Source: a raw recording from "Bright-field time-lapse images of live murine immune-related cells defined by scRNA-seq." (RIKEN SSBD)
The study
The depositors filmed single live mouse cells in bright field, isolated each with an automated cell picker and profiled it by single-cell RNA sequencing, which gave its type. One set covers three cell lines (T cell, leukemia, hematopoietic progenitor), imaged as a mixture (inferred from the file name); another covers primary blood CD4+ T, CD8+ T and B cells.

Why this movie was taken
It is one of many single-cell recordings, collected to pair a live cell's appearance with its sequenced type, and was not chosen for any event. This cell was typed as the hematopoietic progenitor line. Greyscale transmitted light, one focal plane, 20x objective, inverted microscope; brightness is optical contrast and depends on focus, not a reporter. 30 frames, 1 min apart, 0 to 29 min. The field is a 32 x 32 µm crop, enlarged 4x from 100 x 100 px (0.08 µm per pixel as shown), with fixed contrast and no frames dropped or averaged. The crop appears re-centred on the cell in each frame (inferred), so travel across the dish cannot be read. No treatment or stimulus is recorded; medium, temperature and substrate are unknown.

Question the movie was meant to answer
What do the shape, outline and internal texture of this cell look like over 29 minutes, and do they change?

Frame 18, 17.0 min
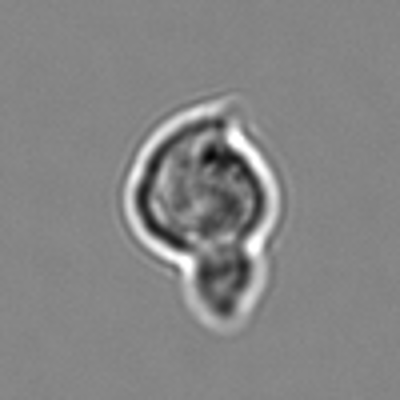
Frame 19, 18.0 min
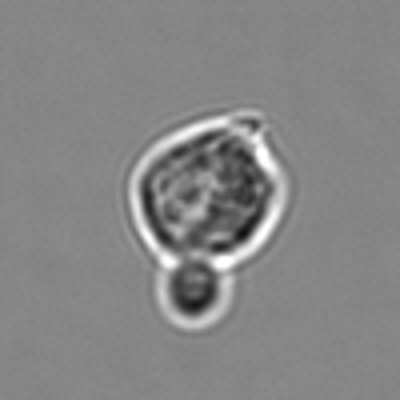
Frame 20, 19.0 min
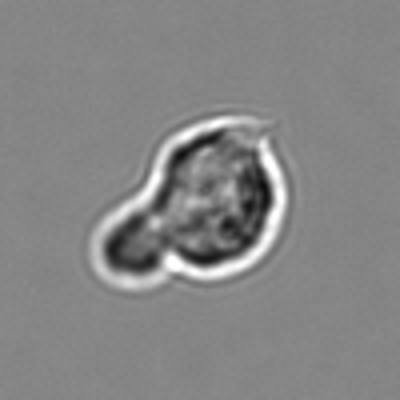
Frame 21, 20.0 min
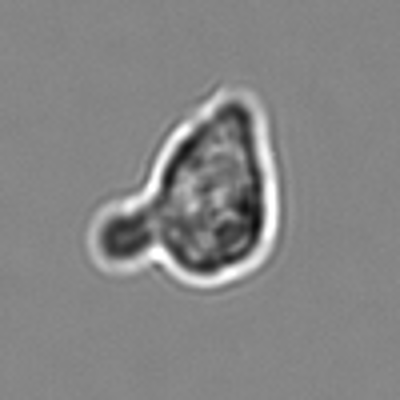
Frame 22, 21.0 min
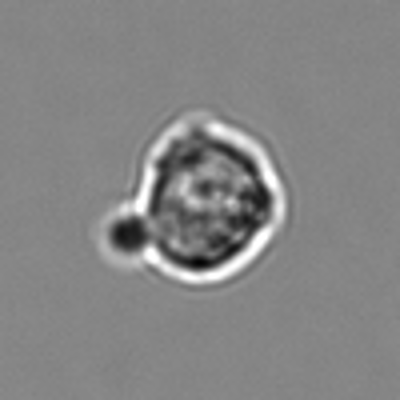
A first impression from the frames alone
The lobe's neck opens at nearly regular intervals of about 3 min. The frames show the neck clearly open, with grey granular cytoplasm crossing it, at 19, 22, 25 and 28 min. It is notched or crossed by a band or margin at 18, 20-21, 23-24 and 26-27 min. The notes describe each opening but not the even spacing. Pulsatile actomyosin contraction with periods of a minute to a few minutes is known in other blebbing and rounded cells. A local contraction-relaxation cycle at one patch of cortex, refilling and draining the same lobe, is my inference. Only four openings were sampled at 1 min, so chance or aliasing of a faster cycle is possible, and a lobe tilting in and out of focus could mimic it.

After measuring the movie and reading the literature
Cell lobe's neck varies, without a proven rhythm
In one filmed blood progenitor cell, the neck of a small lobe opened and narrowed from minute to minute, but four openings sampled once a minute do not prove a 3-minute beat, and the lobe did not fill and drain in step.

Tests that would settle the claim cannot be run: seconds-scale imaging, z-stacks and a myosin or actin reporter. Of the tests that can be run, the neck-width spacing and lobe-area tests came out against a regular fill-and-drain cycle. The claim concerns one lobe with four openings in one cell.

The cell is typed as a mouse hematopoietic progenitor. At 15-17 min it pushes out a lobe that stays pinched at its base until about 27 min, then broadens into the body. It is continuous with the body at start and end, so debris is unlikely.

The first reader described the frames well. The brightness barrier between lobe and body is lowest at 19, 22 and 25 min and low again at 28-29 min. Frames called open beat frames called closed in 27 of 28 pairs by barrier and 26 of 28 by neck width. The neck does change, from 2.0 to above 4 um.

The beat is not established. At one frame per minute, a series with no memory has minima about 2.9 frames apart, and 4-5% of such series give exactly four equally spaced minima. The barrier's period-3 p is 0.0066, but 0.03-0.06 when other periods are allowed, and the period was picked from these frames. Width disagrees on spacing: narrowings are 3, 2 and 4 min apart, with p = 0.27-0.40 over all periods. Two frames called closed are wider than one called open.

Cyclic draining and refilling is not seen: lobe area has no 3-min component (p = 0.77) and does not follow the neck.

The cause is untested. Neck width is greater when the body is more elongated (rho 0.65, p = 0.03), which suggests whole-cell shape change, but this is one of 12 uncorrected correlations. The lobe also becomes softer-edged later, yet halo and sharpness do not follow the openings, so focus is a weaker rival than its look suggests. A single focal plane cannot exclude it. The 1-min sampling could produce an apparent period by aliasing; the 4x enlargement adds no detail, and no frames were averaged or dropped according to the record. Re-centring the crop does not alter neck width (inference).

None of five other movies has a comparable lobe, so replication is not testable. The record mentions none of this and no paper was found. The nearest paper opened describes myosin-rich necks of persistent blebs in confined melanoma cells (PMC8253594). What remains is one new case in an untreated progenitor, with an unproven rhythm.

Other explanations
1) Neck changes follow whole-cell elongation, not a local oscillator (overlaps with the main reading): about 25%. For: body eccentricity correlates with neck width, rho 0.65, p = 0.03, 11 frames. Against: this is one of 12 correlations uncorrected; with the barrier it is -0.46, p = 0.16.
2) Optical: the lobe tilts or changes focus and so mimics opening: about 20%. For: the lobe looks darker and softer in frames 22-28, and its edge sharpness relative to the body falls from 0.64 to 0.40-0.56. Against: neither halo nor sharpness follows barrier or width (absolute rho 0.31 or less, all p 0.35 or more, n = 11). One focal plane cannot exclude it.
3) A real local cortical contraction cycle of about 3 min: about 8%. For: barrier timing; published pulse periods of 60-200 s. Against: uneven width gaps, no area cycle, four openings, no reporter.
4) Faster pulsation aliased by 1-min sampling: about 10%. Cannot be tested here.
5) Attached vesicle or debris: under 5%. The lobe grows from the body at frames 16-18 and merges at 29-30.

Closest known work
Nearest: PMC8253594 (opened, passages), confined melanoma cells: myosin is enriched at leader-bleb necks; loss of ADF plus cofilin-1 leaves long-necked blebs that often never retract. Same: a persistent bleb with a distinct neck. Different: cancer cells, confinement, perturbation; no neck rhythm in the passages read. What is left as new: one untreated mouse progenitor-line cell with a lobe of about 13 min and a variable neck; a new case, not a new kind.
PMC8982894 (opened, passages): mouse blastomere cortical waves, period 150 falling to 80 s; cites 60-200 s for pulsed contractions. Same: similar timescale. Different: embryo cells, travelling waves, no lobe neck.
PMC4709586 (opened, passages): actomyosin droplets with repeated, non-periodic deformation. Same: repetition without a clock. Different: cell-free.
PMC11068741 (opened, passages): THP-1 monocytes blebbing in channels; no neck rhythm in the passages read.
PMC4328143 (abstract only): stable-bleb zebrafish progenitors. Different: polarised migrating cells.
PMC6391022 (abstract only): cytoplasm flows into inflating blebs at constant cell volume, zebrafish germ cells.

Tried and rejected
Lobe by opening the outer outline: cut fell inside the lobe, found another protrusion at frame 20 and nothing at frame 17; not used. Shortest cut through the outer outline: often crossed the lobe and gave an absurd area at frame 18; its null correlations were discarded and the focus, area and elongation tests rerun with the corrected neck. Largest passing disk: capped at 3.92 um; replaced by the minimum chord. Correction to my first draft: it called frame 18 'notched' by mistake; the reader's 18 min is frame 19, which is narrow (2.40 um) as described. Search for a 3-frame instrument cycle in six movies: none in the main movie; two of 30 tests borderline at p about 0.05.

